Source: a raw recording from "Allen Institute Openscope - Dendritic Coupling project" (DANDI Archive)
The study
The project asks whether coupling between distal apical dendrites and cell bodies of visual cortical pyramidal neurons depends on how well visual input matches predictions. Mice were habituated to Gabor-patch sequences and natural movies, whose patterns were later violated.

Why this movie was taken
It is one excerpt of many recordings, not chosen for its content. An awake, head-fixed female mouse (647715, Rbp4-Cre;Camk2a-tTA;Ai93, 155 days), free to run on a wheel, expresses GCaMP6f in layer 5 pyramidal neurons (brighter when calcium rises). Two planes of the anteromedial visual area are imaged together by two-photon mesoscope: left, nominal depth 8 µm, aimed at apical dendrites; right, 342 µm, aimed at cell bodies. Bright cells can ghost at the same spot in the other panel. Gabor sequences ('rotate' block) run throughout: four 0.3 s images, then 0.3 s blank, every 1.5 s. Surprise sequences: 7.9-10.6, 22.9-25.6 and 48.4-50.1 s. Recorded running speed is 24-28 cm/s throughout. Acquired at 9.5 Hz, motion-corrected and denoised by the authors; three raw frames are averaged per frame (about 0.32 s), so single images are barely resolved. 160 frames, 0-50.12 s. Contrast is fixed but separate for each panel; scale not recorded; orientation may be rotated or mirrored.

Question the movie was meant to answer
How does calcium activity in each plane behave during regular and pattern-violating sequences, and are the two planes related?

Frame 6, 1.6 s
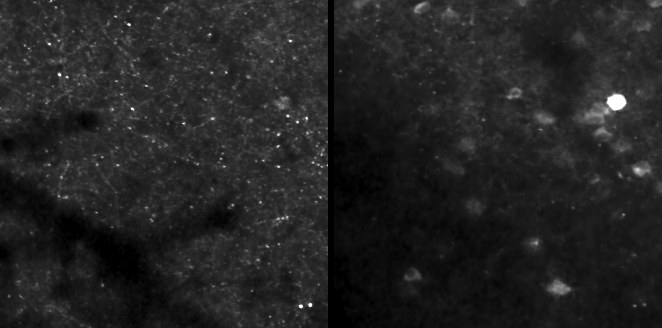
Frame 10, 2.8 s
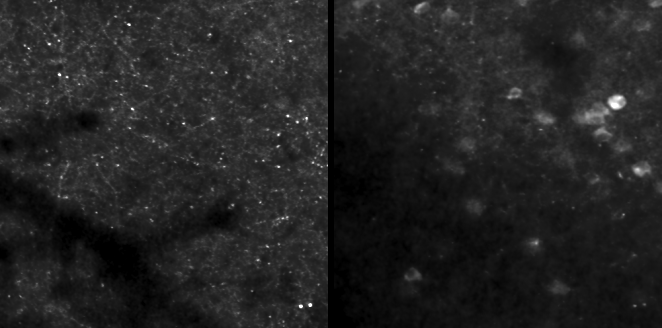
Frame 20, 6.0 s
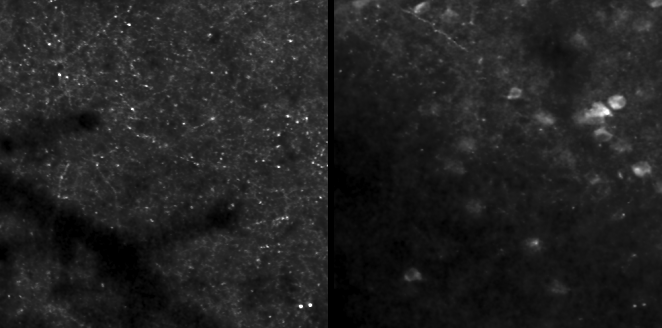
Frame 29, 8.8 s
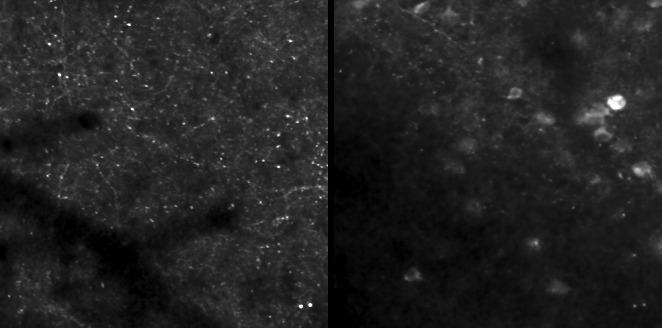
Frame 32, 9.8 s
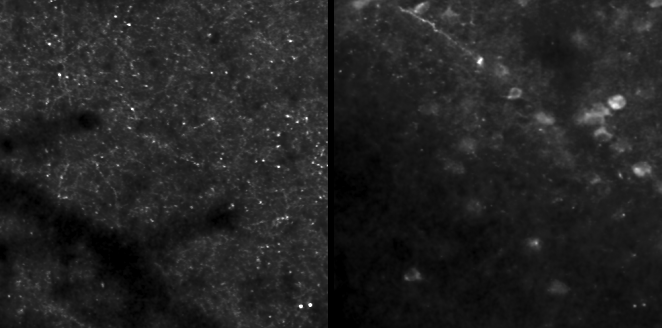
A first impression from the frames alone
Candidate soma-tuft pair in which the size of the punctum event varies between somatic events. Seen: the punctum rises with the soma clearly at 1.6, 22.1 and 28.4 s, weakly at 9.1, 19.5 and 35.9 s, and not at 40.7 s. It usually fades first. Correlation in the notes is 0.76, against time-shifted values that seldom exceed 0.48. The positions do not match, so ghosting does not explain it. Known: somatic events in V1 layer 5 can fade before reaching the tuft (PMC6974354). Inference: one neuron spans both planes, and its bursts invade this branch to a variable degree. The useful new question is whether coupling is graded with somatic event size or all-or-none. A bouton or a co-active cell would look alike, and the punctum was picked out from many.

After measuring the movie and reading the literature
A deep neuron pairs with a distant spot
A deep nerve cell and a tiny spot about 330 micrometres above it light up together in two recordings a week apart, but the spot answers clearly to only five of eight main bursts in the first recording and two of five in the second, and whether it is part of that cell has not been traced.

The two deciding tests, tracing both sites in a z-stack and plotting every event of the full 9.5 Hz sessions, cannot be run on this excerpt. Cell identity and the dendritic nature of the spot are therefore inferred.

A layer 5 cell body in area AM and a small superficial spot, displaced sideways by about 90 pixels, brighten together. The pairing exceeds every circular shift over the whole superficial map, returns in data not used to select it, and is mutual: the spot matches only this soma in the deep plane. The offset excludes same-position ghosting, and surrounding structure stays in focus at hits and misses alike. Three-frame averaging hides the order of events within 0.32 s but cannot create a site-specific match.

Of eight main somatic events the spot answers five clearly, one marginally and two not at all, although one of those misses, at 17.6 s, depends on removing slow drift. Within this clip the response follows somatic event size (rho 0.93, n = 9). This resembles what was reported in V1, where about 40% of somatic events fade towards the tuft depending on amplitude (PMC6974354).

A recording of the same mouse a week earlier registers onto this field, well in the deep plane and weakly in the superficial one. The predicted position again holds a spot paired with the same soma (r 0.66, shift-null maximum 0.49), so the pairing repeats in the one movie where it can be tested. The size rule does not: only two of five events give strong responses, and the largest is not one of them (rho 0.2, by hand). The spot is also only the third-best match for that soma, and one of two split halves chose another spot that failed.

A second site pairs with the soma in that recording, and the two sites differ in two of five events, with the somatic footprint unchanged. This could be branch-selective invasion, known as independent hemi-trees elsewhere (Otor et al. 2022, cited in PMC13537764; original not opened). The evidence is thin: in the main movie the second site answers one of eight events and fires twice without the soma, and the focus at 17 s is not fully matched.

A variably invaded tuft branch is the leading reading, at about 45%. A bouton of the same cell's axon is the main rival, because the response is a compact spot about 2.5 pixels wide with no lit branch; a co-active neighbour comes next. What is left as new is modest: a putative soma-tuft pair found again after a week in AM. No paper on this dataset was found.

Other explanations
1. Axonal bouton of the same neuron (about 30%). For: compact response about 2.5 px, no lit branch. Against: a bouton should report every burst; the 40.7 s miss and the 2 of 5 separated events speak against it. Not excluded.

2. Another, co-active neuron's process (about 20-25%). For: somatic events lean to a late Gabor phase (Rayleigh p about 0.05, n = 9); size dependence does not repeat; weak superficial registration; some punctum peaks without soma. Against: r = 0.83 after removing the mean stimulus phase; only this soma matches; pairing recurs. For the second site this rival is stronger: another bright soma also matches it in the main movie (0.65 v. 0.80), and at 17.0 s a linear branch beside it lights up that stays dark at 31.8 s.

3. Crosstalk (<2%): about 90 px offset; no copy of the punctum in the deep plane.

4. Axial motion (<5% main movie): surroundings unchanged. In the earlier movie surroundings at 17 and 30 s differ (0.89 at site 1, 0.78-0.81 at site 2), so the site difference at 17.0 s may be partly focus; between 30.6 and 31.8 s they match (0.97-0.99).

5. Selection by chance (<1%): map-wide null and split halves passed in the main movie.

6. Processing. Three-frame averaging (0.32 s) hides sub-frame order and could make near-coincident events look simultaneous; it cannot create a site-specific match. Denoising and shrinking may merge neighbouring processes into one spot, and display clipping may flatten the largest responses. The 50 s excerpt gives few events, so size and separation statistics are fragile.

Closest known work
Nearest: PMC6974354 (opened by passages; V1 L5, two planes about 170 um apart, reconstructed neurons). Same: about 40% of somatic events attenuate towards the tuft, depending on amplitude; trunk-tuft amplitude scatter with linear fit. This largely answers the reader's 'graded or all-or-none' question. Differs: here AM, about 330 um, dense labelling, no tracing, one pair seen twice a week apart. That paper found 3% branch-specific events, limited to the smallest.

PMC13537764 (opened by passages): frontal L5 tufts and somata; cites Otor et al. 2022 for independent hemi-trees (original not opened).

PMC13050696 (opened by passages): review of branch-specific and stochastic back-propagation failure.

PMC10860604 (opened by passages): same stimulus, different cells per plane.

Left as new: only the putative same pair re-found after a week in AM, and an untraced hint of two sites separating in 2 of 5 events.

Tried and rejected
Ghosting, soma saturation, defocus, selection among many spots and a shared stimulus phase were tested and do not explain the main-movie pairing. The bead row is not one active branch. Another main-movie soma, (118,248), failed the split-half test in one half (0.04 v. 0.43), so the test can fail. Of four candidates followed up in the LM and one other-mouse movie, 3 failed it and 1 LM soma passed; three further somata in the earlier AM movie passed in both halves, one of them barely (0.34 v. 0.31), so such pairings are not unique to this cell. The scan of the last movie was cut in the printout. Dependence on surprise was not tested. Two last literature searches were refused at the limit. Tests that the claim needs and that cannot be run here: tracing in a z-stack, and the full 9.5 Hz sessions.

